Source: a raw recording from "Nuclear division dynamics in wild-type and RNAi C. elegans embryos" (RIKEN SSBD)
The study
A collection of 3D time-lapse DIC recordings of early C. elegans embryos, either wild type (N2) or with one gene silenced by RNAi, made to measure nuclear division dynamics.

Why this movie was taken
It is one recording of many, not chosen for what it shows, and may be uneventful. The gene T20H4.5 was silenced by RNAi; the record does not say what the gene does, or how or when the RNAi was given. The imaging is label-free DIC, so there is no fluorescent marker and grey levels do not report any molecule. The six panels are six focal planes of the same embryo, 3.5 µm apart, in reading order; a nucleus can pass from one panel to the next, and anything between planes may be missed. Scale 0.158 µm per pixel. 179 frames, 40 s apart, 0 to 118.7 min from the start of recording; time since fertilisation is not recorded. Anterior is not marked. Each frame was shrunk and divided by its median brightness, so overall brightness changes between frames cannot be interpreted. 32 frames are missing and appear black; these are gaps in the copy, not events.

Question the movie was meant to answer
When and where do nuclei divide in an early embryo after T20H4.5 RNAi, and does this differ from wild type?

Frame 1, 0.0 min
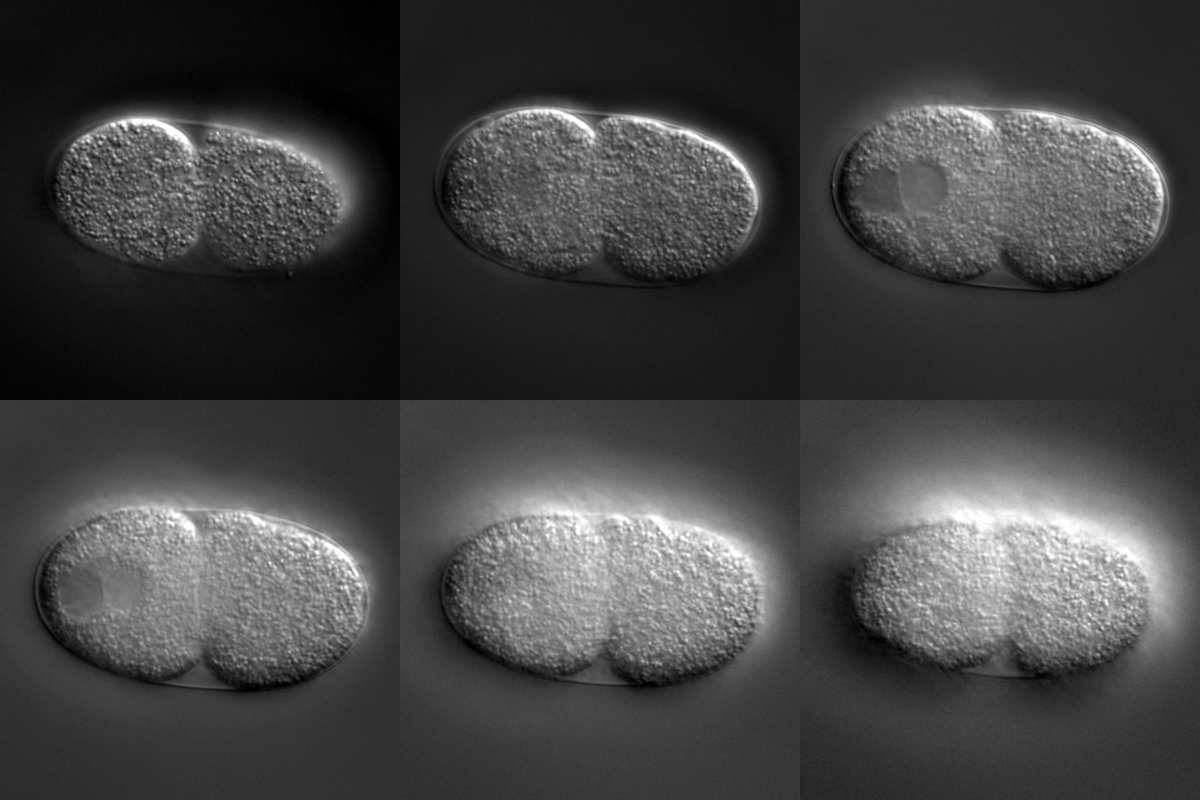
This is a *C. elegans* zygote inside its eggshell, normally a cell that polarises and then divides unequally. Sperm centrosomes trigger actomyosin flow toward the anterior, which segregates the PAR proteins and often pinches the cell in a transient pseudocleavage furrow. The maternal pronucleus then travels along microtubules to the paternal one, the pair centres and rotates, and the spindle is displaced posteriorly to make a larger AB and a smaller P1. The recording asks whether losing T20H4.5 changes when and where these divisions occur. The gene encodes NDUFS8, a core subunit of mitochondrial complex I, and feeding RNAi against it cut complex I-dependent respiration of adult worms' mitochondria to 57% of wild type [PMC2719872]. Slowed cycles would therefore be plausible, although the extent of silencing in this embryo is unknown.

The embryo appears to be at pronuclear meeting. Two smooth discs, which exclude the yolk granules that roughen the cytoplasm, lie pressed together in one half, and no nucleus is visible in the other. A deep furrow indents the middle, yet granular cytoplasm seems continuous across it in the central planes, so I read this as pseudocleavage rather than a finished division. Pronuclei normally meet posteriorly, so the half holding them is probably posterior. A two-cell embryo with a binucleate cell is less likely, but only the furrow's relaxation would settle it.

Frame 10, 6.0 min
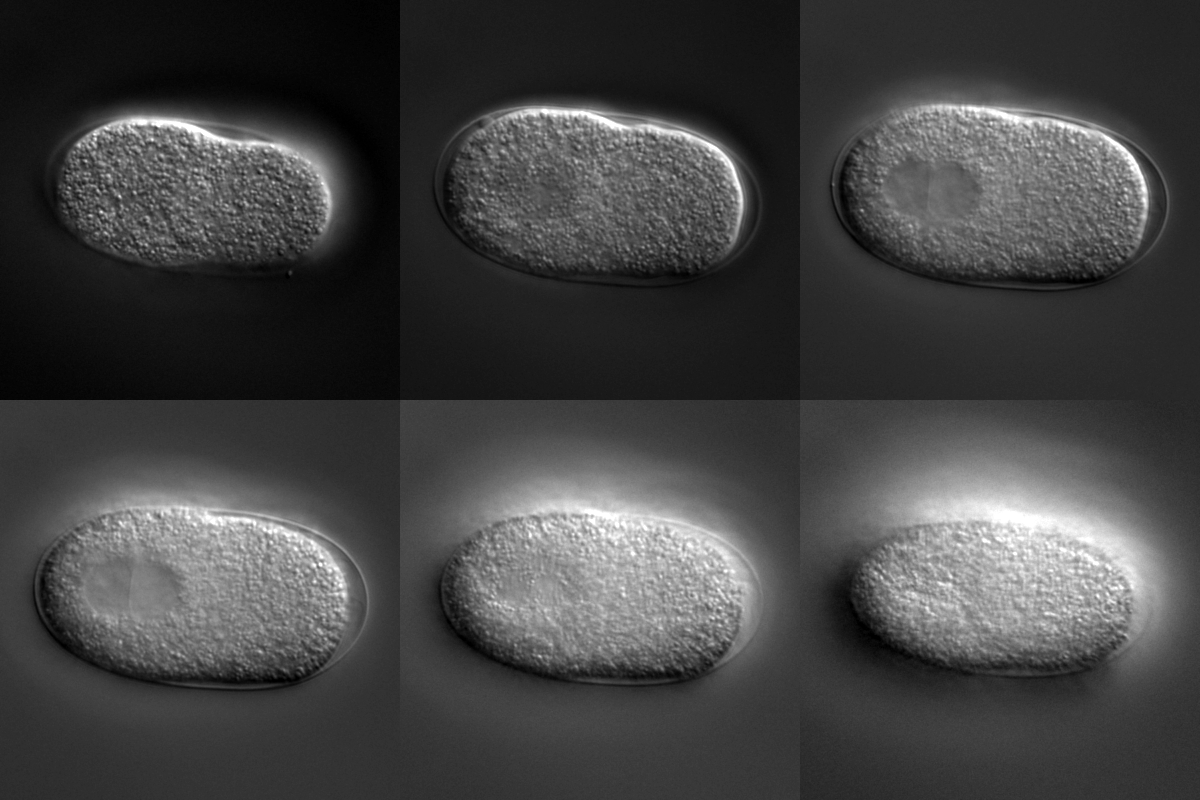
The zygote is still one cell, and its pronuclear pair is now centring. The furrow was deep through 1.3 min, began to open by 2.0 and is now only a shallow dent on one side, with granular cytoplasm continuous between the halves. This confirms pseudocleavage, probably because the actomyosin contractility behind it is subsiding, and rules out a binucleate two-cell embryo.

Meanwhile the pair has moved gradually from about a fifth to nearly a third of the way along the egg, supporting that pole as posterior. In wild type, dynein pulling on centrosomal microtubules drives this step. The two pronuclei are now similar in size and stay flattened together, their shared boundary still across the long axis. Rotation of the centrosome–pronuclear complex is therefore probably not complete, and their envelopes still look intact.

Late in the interval, the presumed anterior end drew back from the eggshell, perhaps through cortical contraction as the cell reshaped. Nothing here yet shows an RNAi effect.

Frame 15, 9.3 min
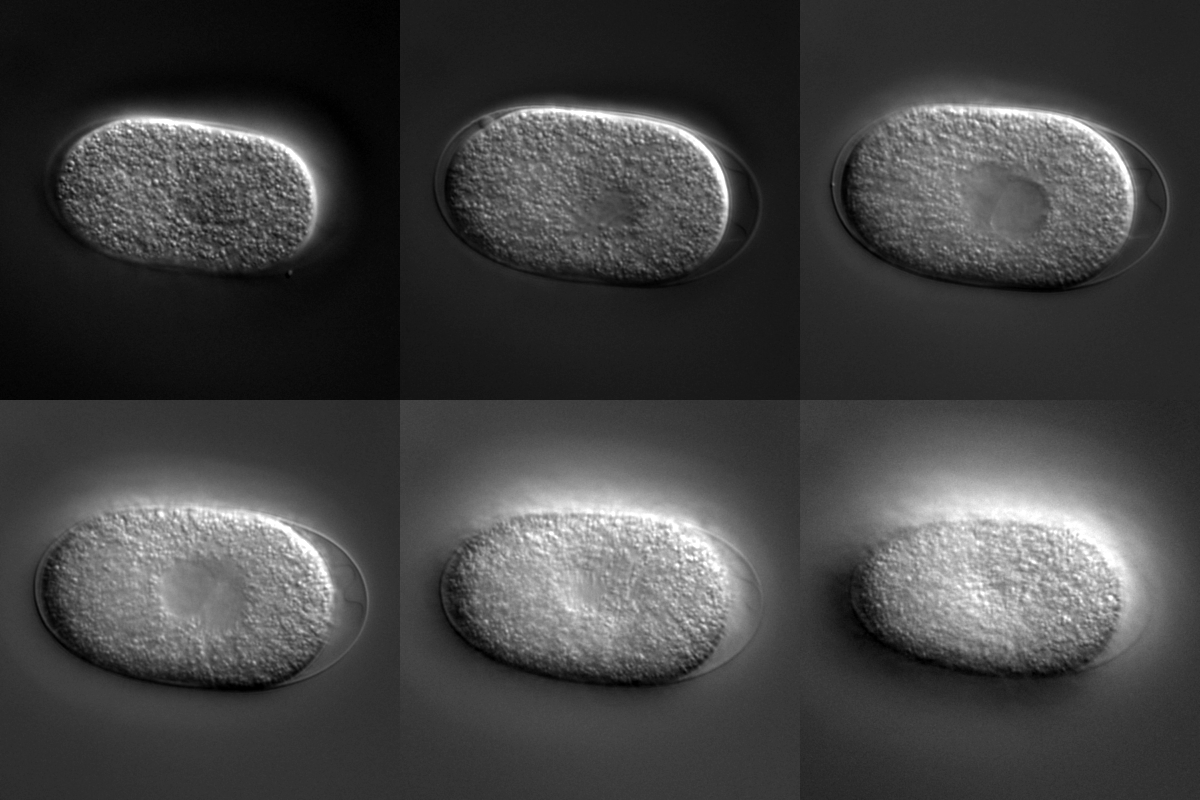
The zygote has carried its pronuclear pair to the cell's centre and slightly past it, away from the presumed posterior pole. The pair passed about 40% of cell length at 7.3 min and nearly half at 8.0, and now lies at roughly 55–60%, moving faster than before. Dynein acting on astral microtubules is the likely driver. The small overshoot partly reflects the presumed anterior cortex retreating further from the eggshell, so it is not clearly an RNAi effect.

The complex also seems to be turning. The pronuclear boundary lay across the axis at 7.3 min, then became oblique, and the two sides now sit at different depths. That fits rotation bringing the centrosomes toward the long axis, though they are not resolved. Granules form streaks around the pair, probably ordered by growing asters.

The pair is more compact and its outline less crisp, perhaps nearing envelope breakdown, but no spindle is visible. The pseudocleavage furrow is gone and the cell remains undivided.

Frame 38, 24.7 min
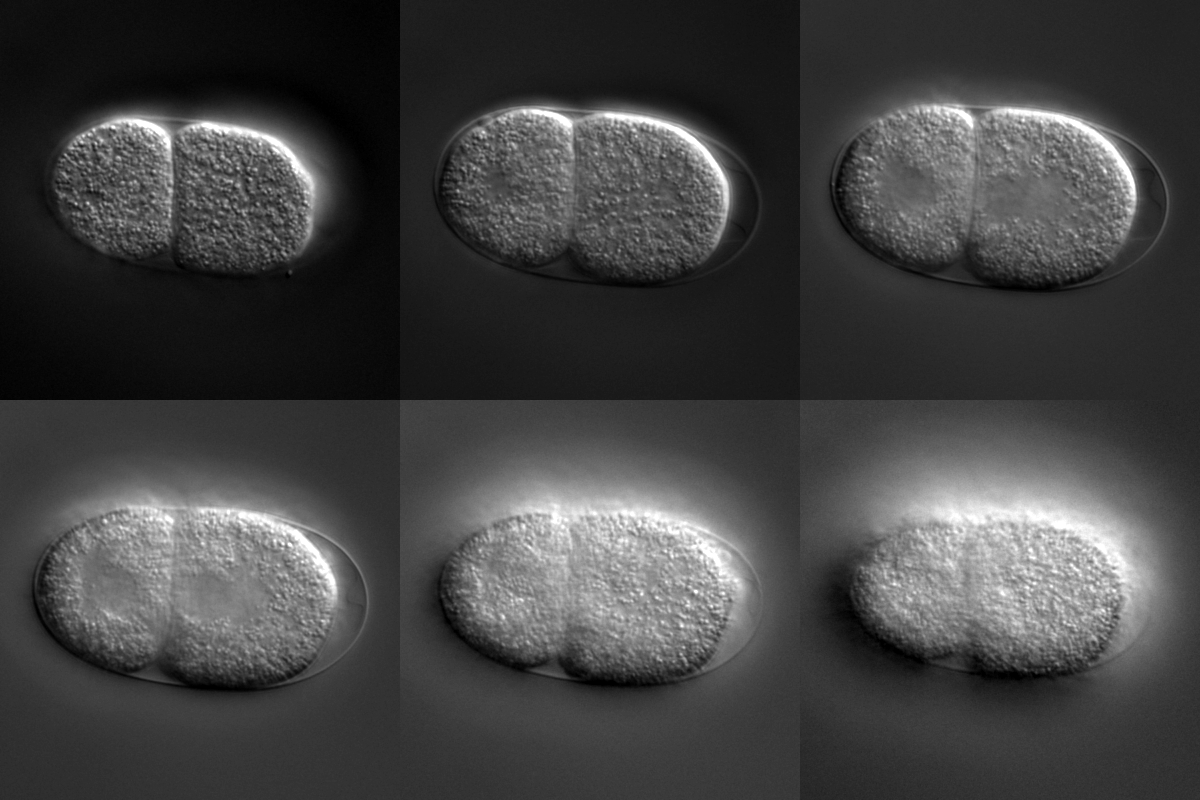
The zygote has completed its first mitosis and cytokinesis, giving two unequal cells. By 12.0 min the pronuclear outlines had blurred, probably at or near envelope breakdown. By 17.3 min two granule-poor zones lay apart along the long axis, as expected for anaphase or telophase asters, so the mitotic axis was longitudinal. Metaphase itself was not seen.

The furrow was a notch on one side at 17.3 min, cut deeper from that side at 19.3, and formed a complete boundary by 22.0. Asymmetric ingression also occurs in wild type. Unlike the pseudocleavage furrow, it has not relaxed.

The cell at the presumed anterior end is longer, about 55% of the total, supporting its identity as AB and the other as P1. Cortical pulling, stronger posteriorly in wild type, would displace the spindle this way, so polarity appears intact. Both cells now have a diffuse clear zone, probably a re-forming nucleus. The step to first cleavage looks slow: about 11 min passed from the pair lying near a third of the way along the cell to furrowing, against about 7 min from a similar stage in a wild-type embryo of the same collection.

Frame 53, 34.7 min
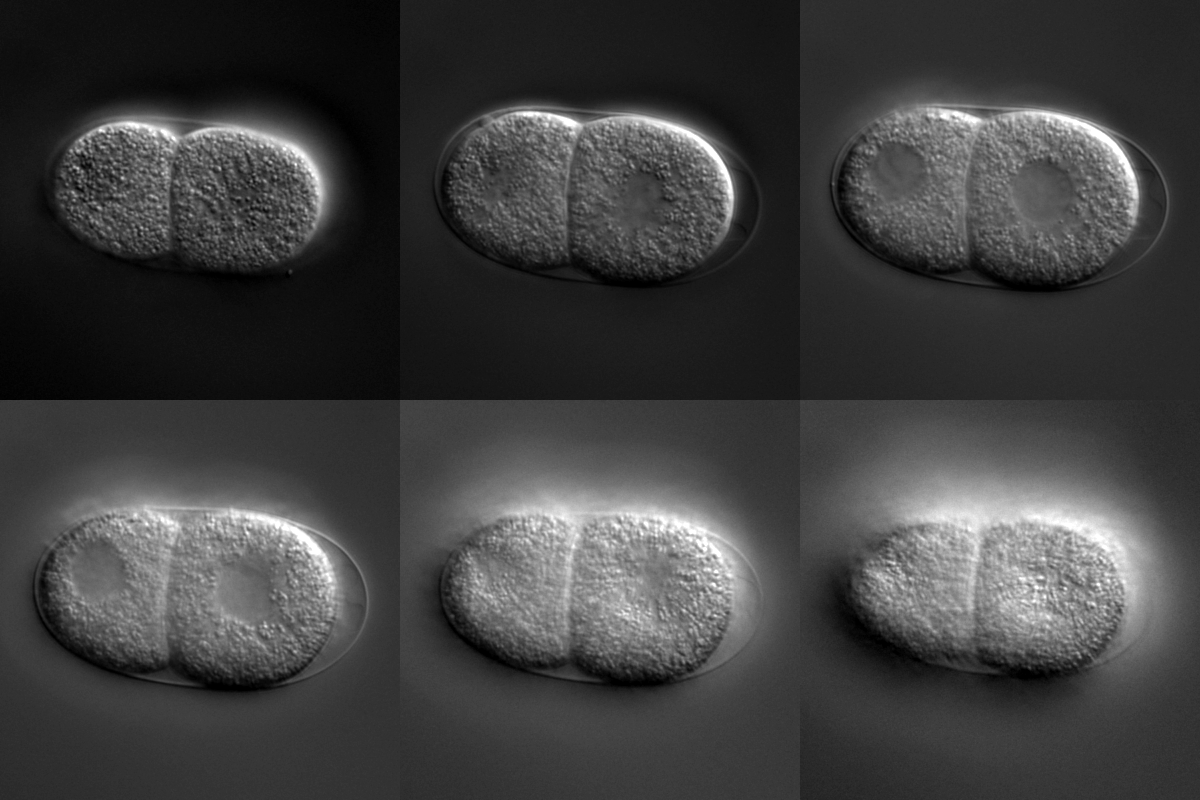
Both daughter cells have passed through interphase without dividing, and AB now appears to be preparing for mitosis. The diffuse clear zones became distinct round nuclei by about 28–29 min, excluding yolk granules. The AB nucleus then enlarged noticeably as nuclear import and chromatin decondensation presumably proceeded, probably alongside DNA replication; DIC cannot show S phase.

The AB nucleus moved from near the shared boundary to almost mid-cell, whereas the P1 nucleus shifted away from the boundary toward the posterior and one side. Centrosomal microtubules and dynein probably position both, but P1's later rotation onto the long axis is not visible.

By 33.3–34.7 min AB had rounded, bowing the contact into P1, as expected if its cortical tension or pressure rises before mitosis. Its larger nucleus, slightly ragged edge and surrounding granule streaks suggest late prophase with growing asters. AB thus seems ahead of P1, the wild-type order. Some 17 min after the first furrow appeared, neither cell has a visible spindle. That is slow: in four wild-type embryos of this collection AB was already furrowing 13–14 min after the first furrow.

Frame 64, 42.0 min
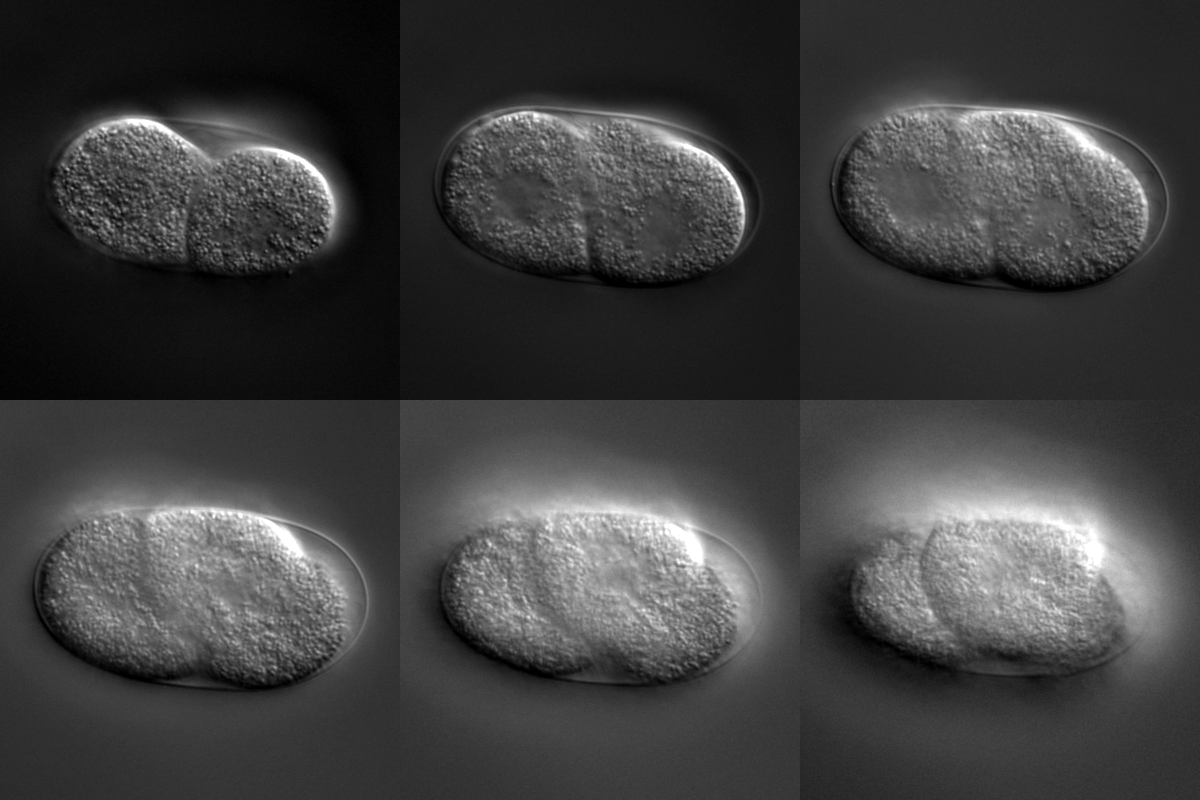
AB has entered and passed through mitosis and is now beginning to divide, ahead of P1. Its nucleus stayed round through about 37 min, then shrank and blurred by 38.7–39.3, probably envelope breakdown. At 40.7 it was essentially lost from the middle planes, with granule-poor zones appearing above and below, as expected if the spindle poles separate mainly through the depth of the embryo. The spindle itself is not resolved.

By 42.0 AB has elongated obliquely and indented at its anterior side, probably the cytokinetic furrow; no complete boundary is visible. Its deeper half has slid posteriorly over P1 while its shallower half leans anteriorly. In wild type, this skew of a transverse spindle inside the confining eggshell places ABp and ABa, so these are their likely identities.

P1's nucleus has moved toward mid-cell and lost its crisp edge, suggesting centration and approaching envelope breakdown. The order remains wild-type, but about 25 min separate the first and AB furrows, nearly twice the 13–14 min of four wild-type recordings.

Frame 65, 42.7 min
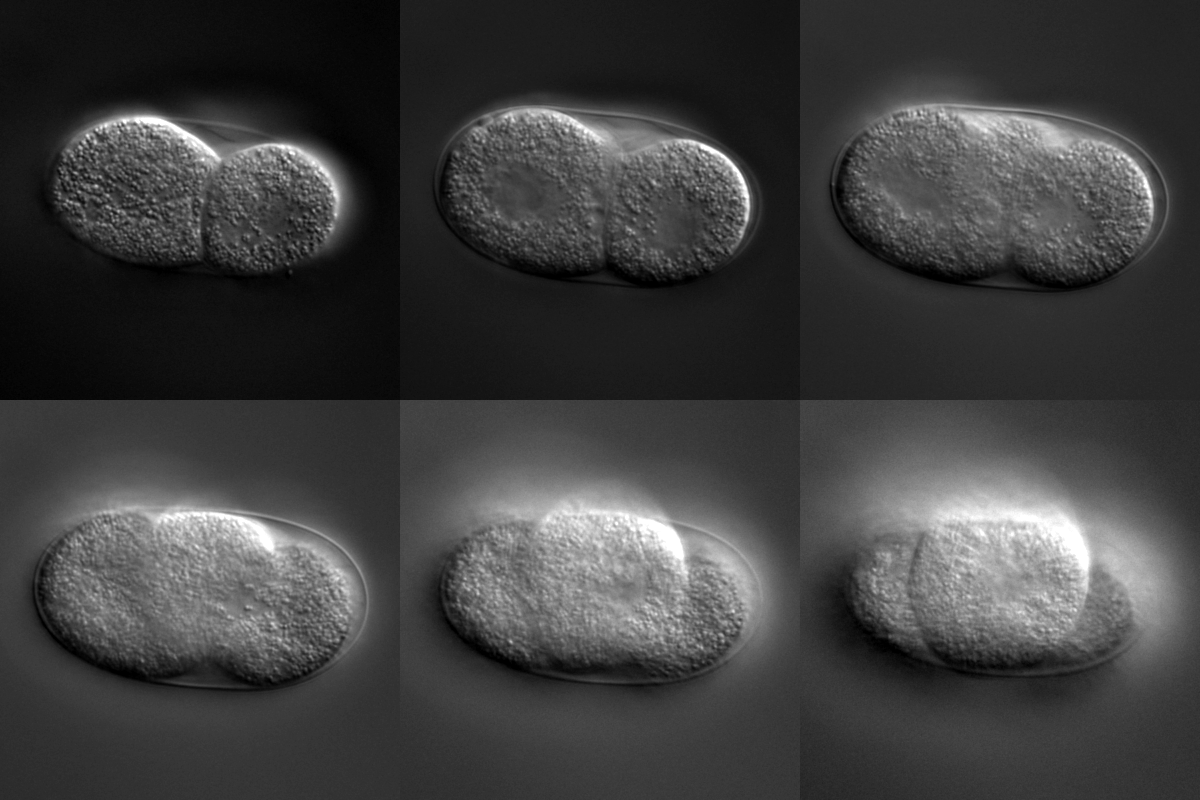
AB is cleaving into two daughters, its furrow now unmistakable. Within 40 s the anterior-side notch has deepened and both halves have rounded up. The shallower half has become a compact cell at the anterior pole, and the deeper half is a rounded cell lying over the embryo's middle. This fits an actomyosin ring constricting while the separating spindle poles draw the halves apart. In the middle planes the partition is still indistinct, so closure of the furrow is not established.

The presumptive ABa has slipped slightly into the space at the anterior eggshell, and its contact with P1 has shifted the same way in the shallow planes, supporting the ABa/ABp assignment. A granule-poor centre in ABa is probably a centrosomal region with a nucleus about to re-form.

P1 remains undivided. Its clear zone is now oblique and drawn out rather than round, which suggests it has entered mitosis, although no spindle is resolved. P1 therefore lags AB, as in wild type, with no spatial defect evident.

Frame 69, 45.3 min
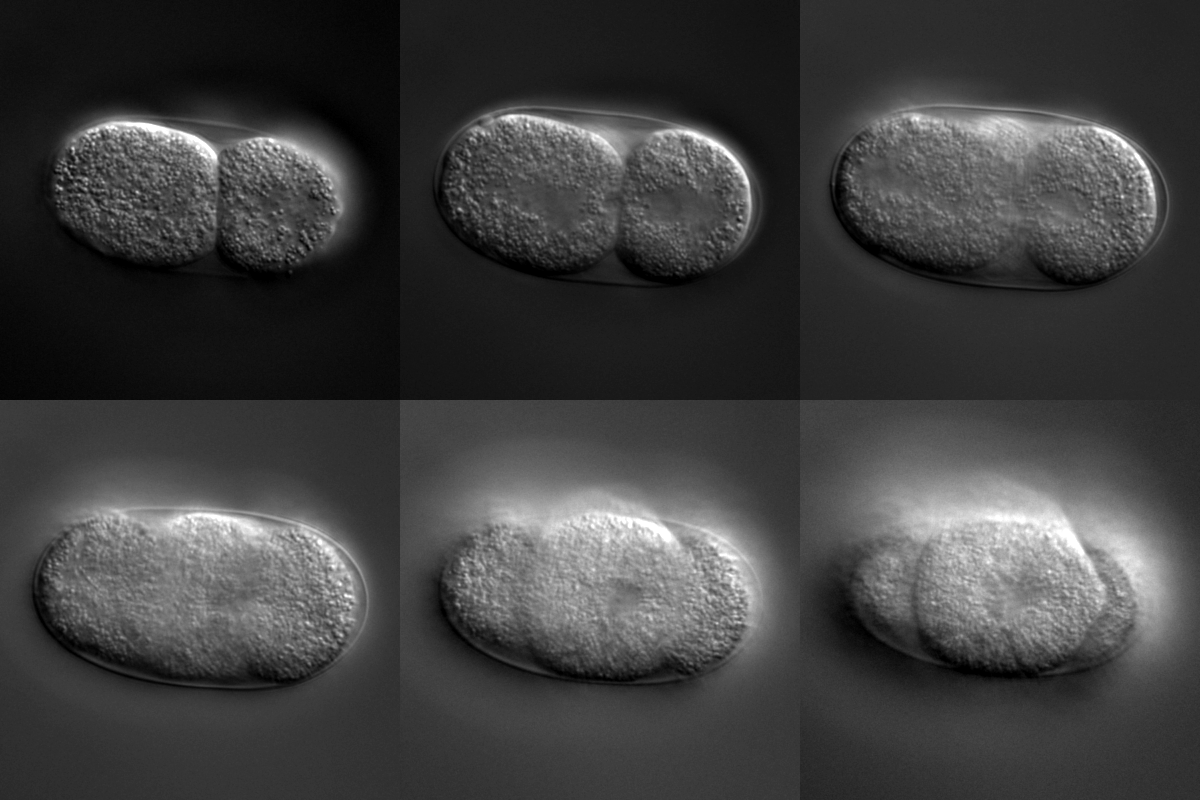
P1 is now well into mitosis, while AB's two daughters settle against each other. P1's granule-poor zone was compact and off-centre, then stretched obliquely by 44.0 min. By 45.3 its clearest part lies close to the contact with ABa, with a fainter smooth area toward the posterior in the adjacent plane. P1 has also lengthened slightly, pushing that contact anteriorly. This fits a roughly longitudinal spindle, tilted in depth, that is probably entering anaphase, but no chromosomes or furrow are visible.

ABa has spread across the anterior pole, and the deep notch between it and ABp has largely flattened. Cortical tension probably falls as AB exits mitosis, letting the daughters spread within the eggshell. Furrow regression is the alternative, because their mid-plane boundary is still indistinct. Each daughter contains a granule-poor centre, smooth in ABa, where a nucleus is probably re-forming.

P1 trails AB, the wild-type order, but is still unfurrowed more than 3 min after AB's furrow appeared, whereas P1 followed within 2–3 min in three wild-type embryos.

